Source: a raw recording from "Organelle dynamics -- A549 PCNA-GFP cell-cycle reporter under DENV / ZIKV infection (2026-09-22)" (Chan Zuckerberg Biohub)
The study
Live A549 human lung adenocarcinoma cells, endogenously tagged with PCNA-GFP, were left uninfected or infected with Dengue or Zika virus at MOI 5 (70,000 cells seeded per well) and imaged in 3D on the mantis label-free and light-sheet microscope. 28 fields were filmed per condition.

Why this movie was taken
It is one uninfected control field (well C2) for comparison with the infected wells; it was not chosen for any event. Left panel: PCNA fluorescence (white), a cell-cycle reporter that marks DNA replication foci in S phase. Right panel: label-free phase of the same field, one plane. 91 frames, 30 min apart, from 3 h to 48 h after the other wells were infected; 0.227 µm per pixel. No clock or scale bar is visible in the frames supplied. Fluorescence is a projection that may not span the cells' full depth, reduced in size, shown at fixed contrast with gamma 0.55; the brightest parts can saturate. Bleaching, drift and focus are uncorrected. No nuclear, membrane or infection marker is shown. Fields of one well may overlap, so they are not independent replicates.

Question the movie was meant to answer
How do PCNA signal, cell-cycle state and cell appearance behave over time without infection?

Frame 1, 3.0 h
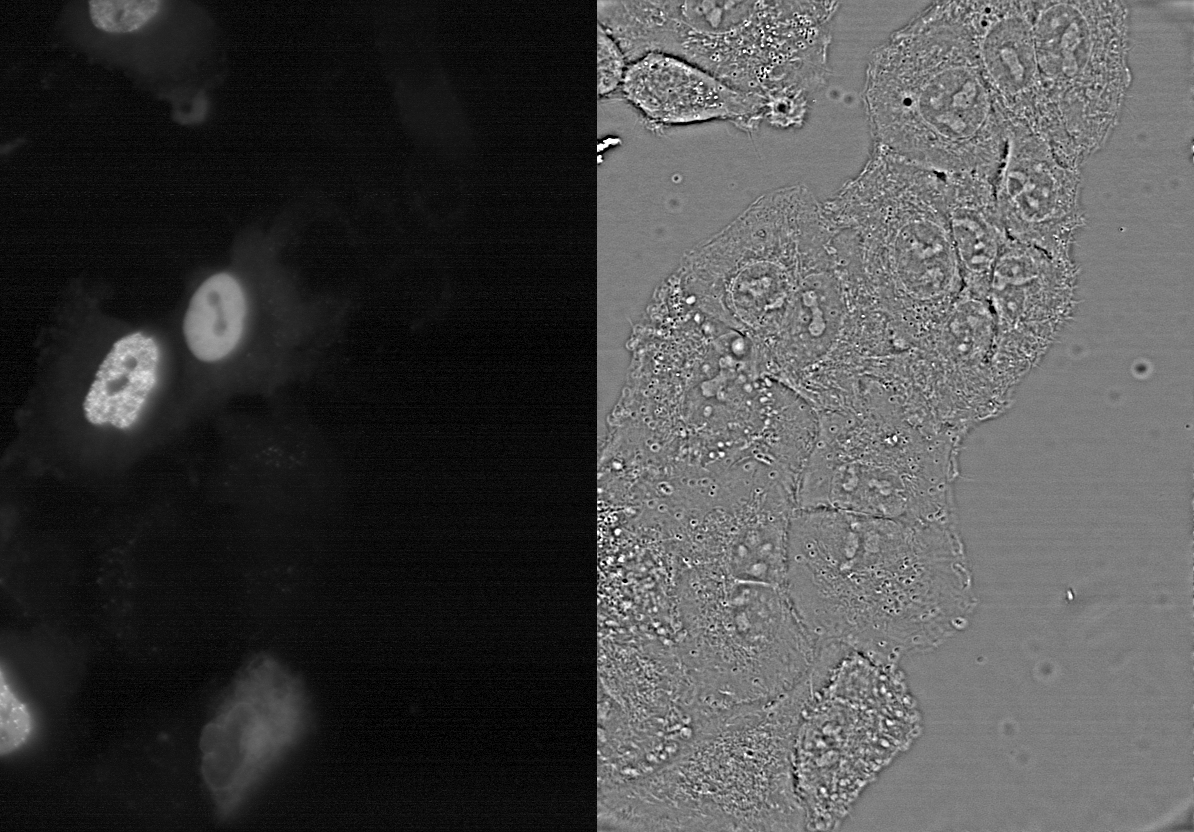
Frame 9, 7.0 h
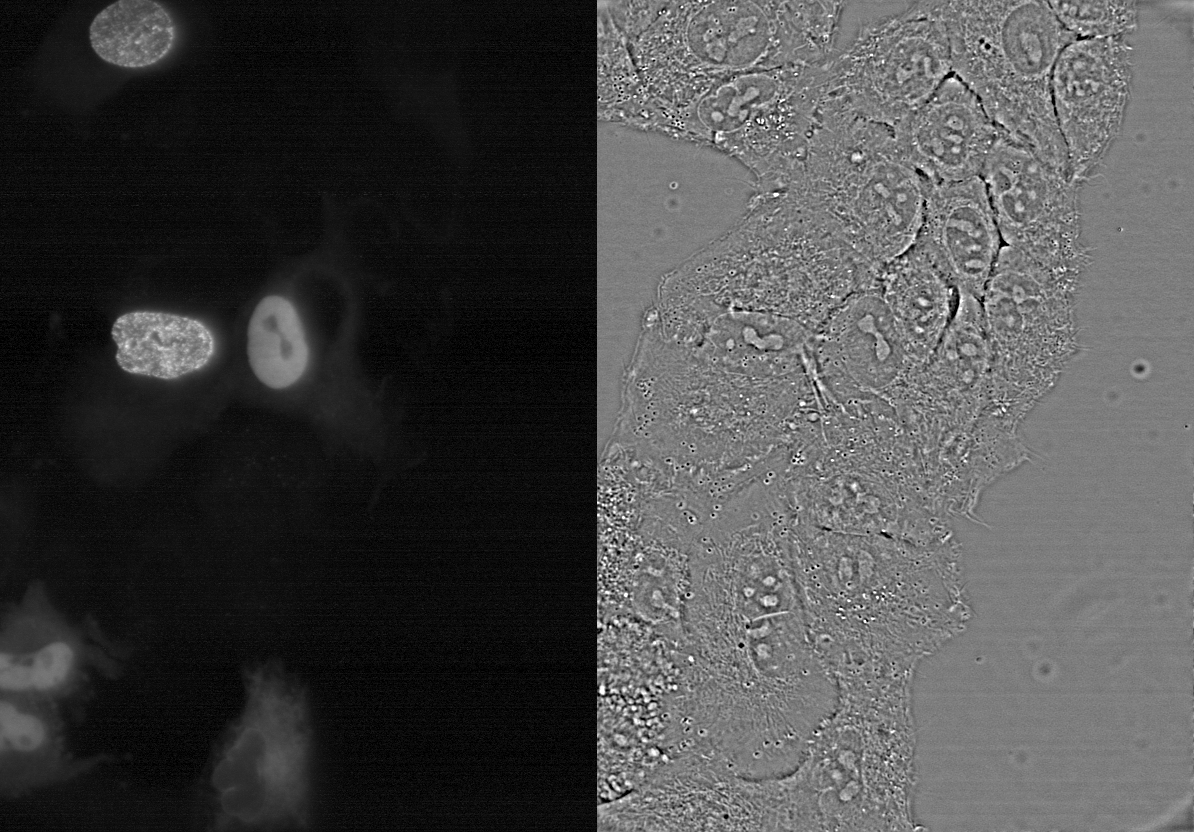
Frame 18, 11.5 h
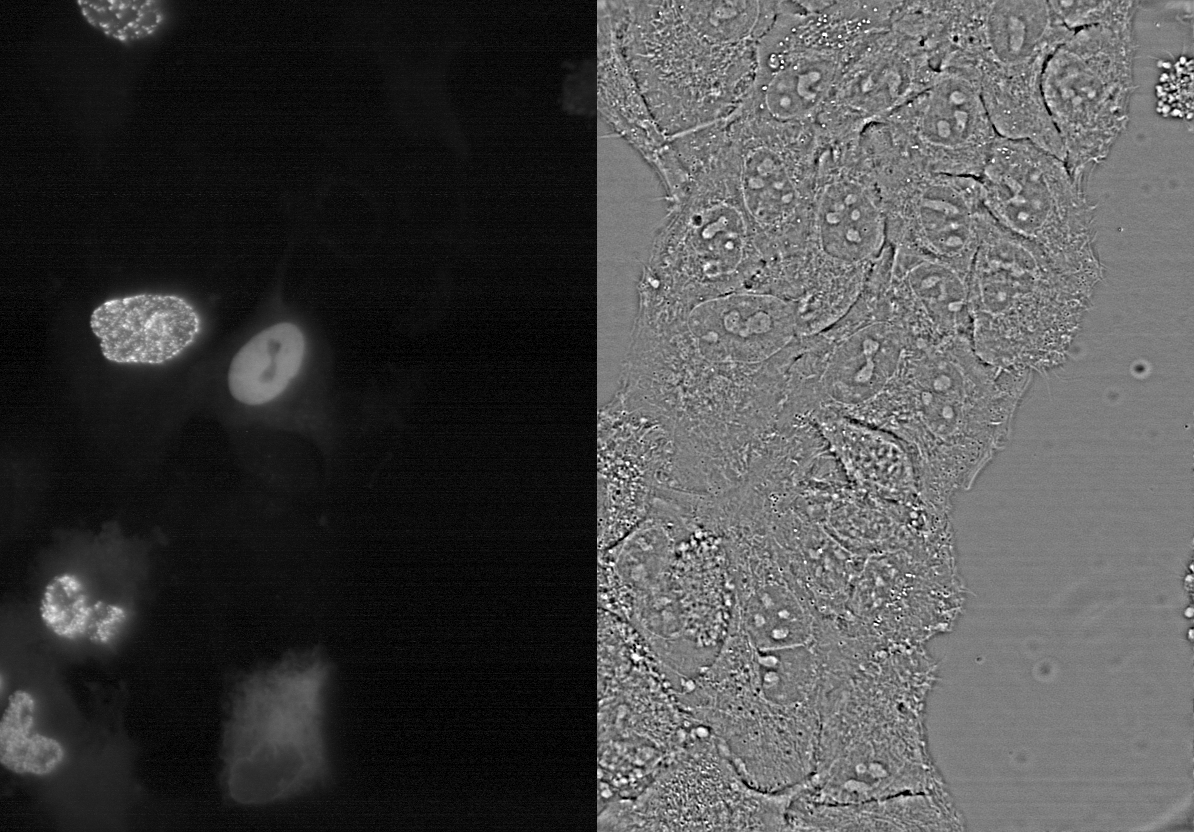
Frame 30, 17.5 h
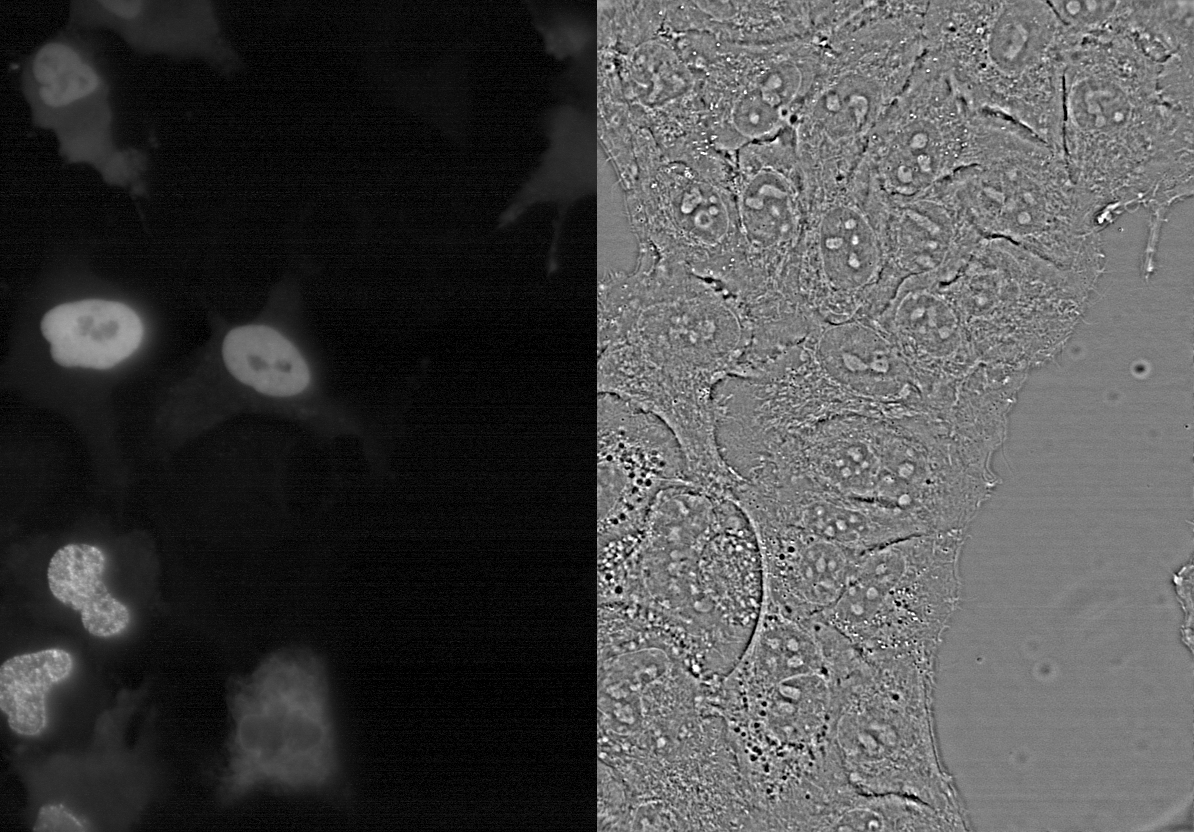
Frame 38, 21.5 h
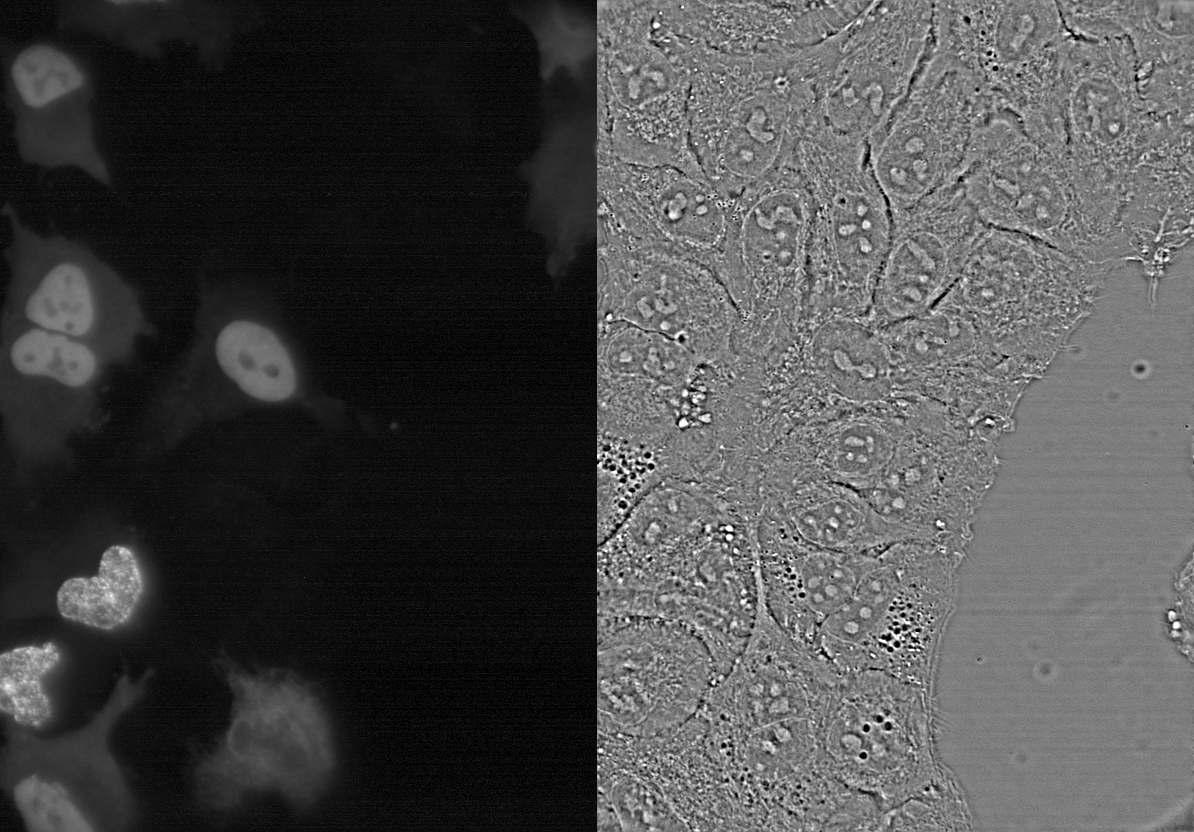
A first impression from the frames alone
A nucleus-sized void opens in a tagged cell's cytoplasm where an untagged neighbour divides: transient wrapping or cell-in-cell contact. Seen: from 5.5 to 7 h the dim cytoplasmic PCNA of the long-smooth cell surrounds a dark oval, first round and then elongated. It is not evident at 4 h and no longer clear at 8 h. In the label-free panel the same place holds the untagged cell rounded at 5.5 h and then one of its daughters. Inference: the mitotic cell may have rounded against, under or through the tagged cell's lamella, which then bordered or briefly enclosed it. Known from other work: mitotic rounding can promote entosis. The host waits until 30 h to replicate; nothing here shows the two facts are linked. A vacuole or simple displacement of a thin lamella are alternatives.

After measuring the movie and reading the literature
New daughter cell briefly ringed by its neighbour
In one event, an untagged lung cancer cell that had just divided left one daughter ringed for about two hours by a tagged neighbour's cytoplasm in the flattened image; the ring then opened and the daughter lived on, but whether it was enclosed or only lay over or under a thin part of the neighbour cannot be told.

What could not be tested comes first: whether the ring closed above and below the daughter. Only a projection and one phase plane are available, and a projection alone can turn a cell lying over or under a thin lamella into a ring. Everything rests on one event.

A tagged A549 cell spreads a dim skirt of PCNA-GFP cytoplasm. An untagged neighbour, sitting in a notch of that skirt, rounds at 4.5 h and has split by 5.0 h. At 5.5 h one daughter lies where tagged cytoplasm had been: signal at that spot runs 22, 25, 20, 14, then 6.8 over f2-f6. From 5.5 to 7 h tagged cytoplasm surrounds the dark centre at all angles: weakest rim 14-18, core 6.5-8.6, faint rims of other untagged cells 5-8. The hole covers 63-90 square micrometres and holds a nucleus with nucleoli. By 8 h the far rim has gone while the daughter stays. Its nucleus can be followed to 19 h, enlarging and alive.

The void is therefore real, but division took place beside it and only a finished daughter occupied it.

The likeliest meaning is that the daughter, re-spreading over or under a thin lamella, displaced or thinned it around its nucleus. Side arms closing round it are possible. True enclosure is least likely: the host nucleus stays oval, no entotic vacuole is visible, and release is quick. One measurement counts against a clean hole. Compared with the same area after opening, at matched distance from the bright nucleus, the void keeps about 1.5-3 extra units, or 7-15% of the rim. Scatter from the ring or a thin cover would explain it, so a cover is not excluded.

Two other untagged divisions beside the same tagged cell made no ring: 1 of 3 inspected, so neighbouring division is not sufficient and its causal role is untested. No matching event was found in five other movies among the hits inspected, but some single-frame hits were not viewed and eligible divisions could not be counted. Look-alikes exist: an untagged cell hemmed in by several tagged cells, and vacuoles with a round juxtanuclear body inside a tagged cell of the Zika field. They show that a dark oval alone is not diagnostic; here the daughter's traced origin and nucleoli identify it.

Daughters entering adherent neighbours around mitosis are established, including in unperturbed cancer lines (PMC5505699), and inner-cell escape is described (PMC7563411). What remains is one short, reversible contact around a surviving A549 daughter, absent from the record. The unprojected stack at 5-8 h would decide it.

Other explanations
1. Lateral wrapping by side arms, open above (about 21%). For: notch round the mother at f3-f4 and an arm left to the north at f11. Against: the later void centre was already lamella at f2-f4.
2. Brief true cell-in-cell or partial entosis (about 6%). For: follows division closely, as in published mitotic entosis; residual core signal allows a thin cover. Against: no crescent host nucleus or visible entotic vacuole, release within about 2 h, survival; closure in z untested.
3. Vacuole, droplet or organelle mass (<1%): the void holds a nucleus with nucleoli traced from a division. Such bodies do mimic it: droplets in main f67-f73; in the Zika field, vacuoles and a round juxtanuclear granular body beside an indented nucleus, identity not established.
4. The daughter's own perinuclear signal (about 2%): the far rim at (350,300) fell from 12.6-18.8 (f8-f10) to 6.1 (f11) while the daughter stayed.
5. Drift, focus or display artefact (<1%): checks. Projection is not such a minor rival: it could by itself turn an over- or underlap into a ring, which is part of the leading explanation.
A link to the host's replication at 30 h is untested.

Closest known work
PMC5505699 (opened), nearest: mitosis-driven entosis in adherent cells. Same: a daughter entering an adherent interphase neighbour during or shortly after mitosis, including unperturbed MCF7 and HCT116. Different: full internalisation shown by confocal and CLEM, with death the predominant inner-cell fate; here closure in z is unproved, the ring reopens in about 2 h and the daughter lives. The passages read do not mention A549.
PMC7563411 (opened): review; inner cells may divide in or escape from hosts undamaged; crescent host nucleus and vacuole mark entosis, neither seen here.
PMC4696517 (opened): MDCK cells round against neighbours or escape confinement, and daughters return. No ring in a neighbour's cytoplasm in the passages read.
PMC10173786 (title and opening only): lamellipodia-like protrusions at epithelial junctions, general background.
Left as new: only one short, reversible projected ring round a surviving A549 daughter.

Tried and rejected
A phase-texture detector for rounded cells, meant to count untagged divisions touching tagged cells, picked up mainly interphase nuclei, edges and droplets (181 candidates) and was discarded; no frequency is claimed.
Other closed-hole hits inspected were droplets, vacuoles, gaps between tagged cells, dim patches in tagged cells or the juxtanuclear body in the Zika field. Some single-frame hits in the control movies were not inspected.
My first claim that glare explains most of the void's residual signal was tested by distance matching and weakened. The 3D stacks and membrane virtual stain named in the record were not available.

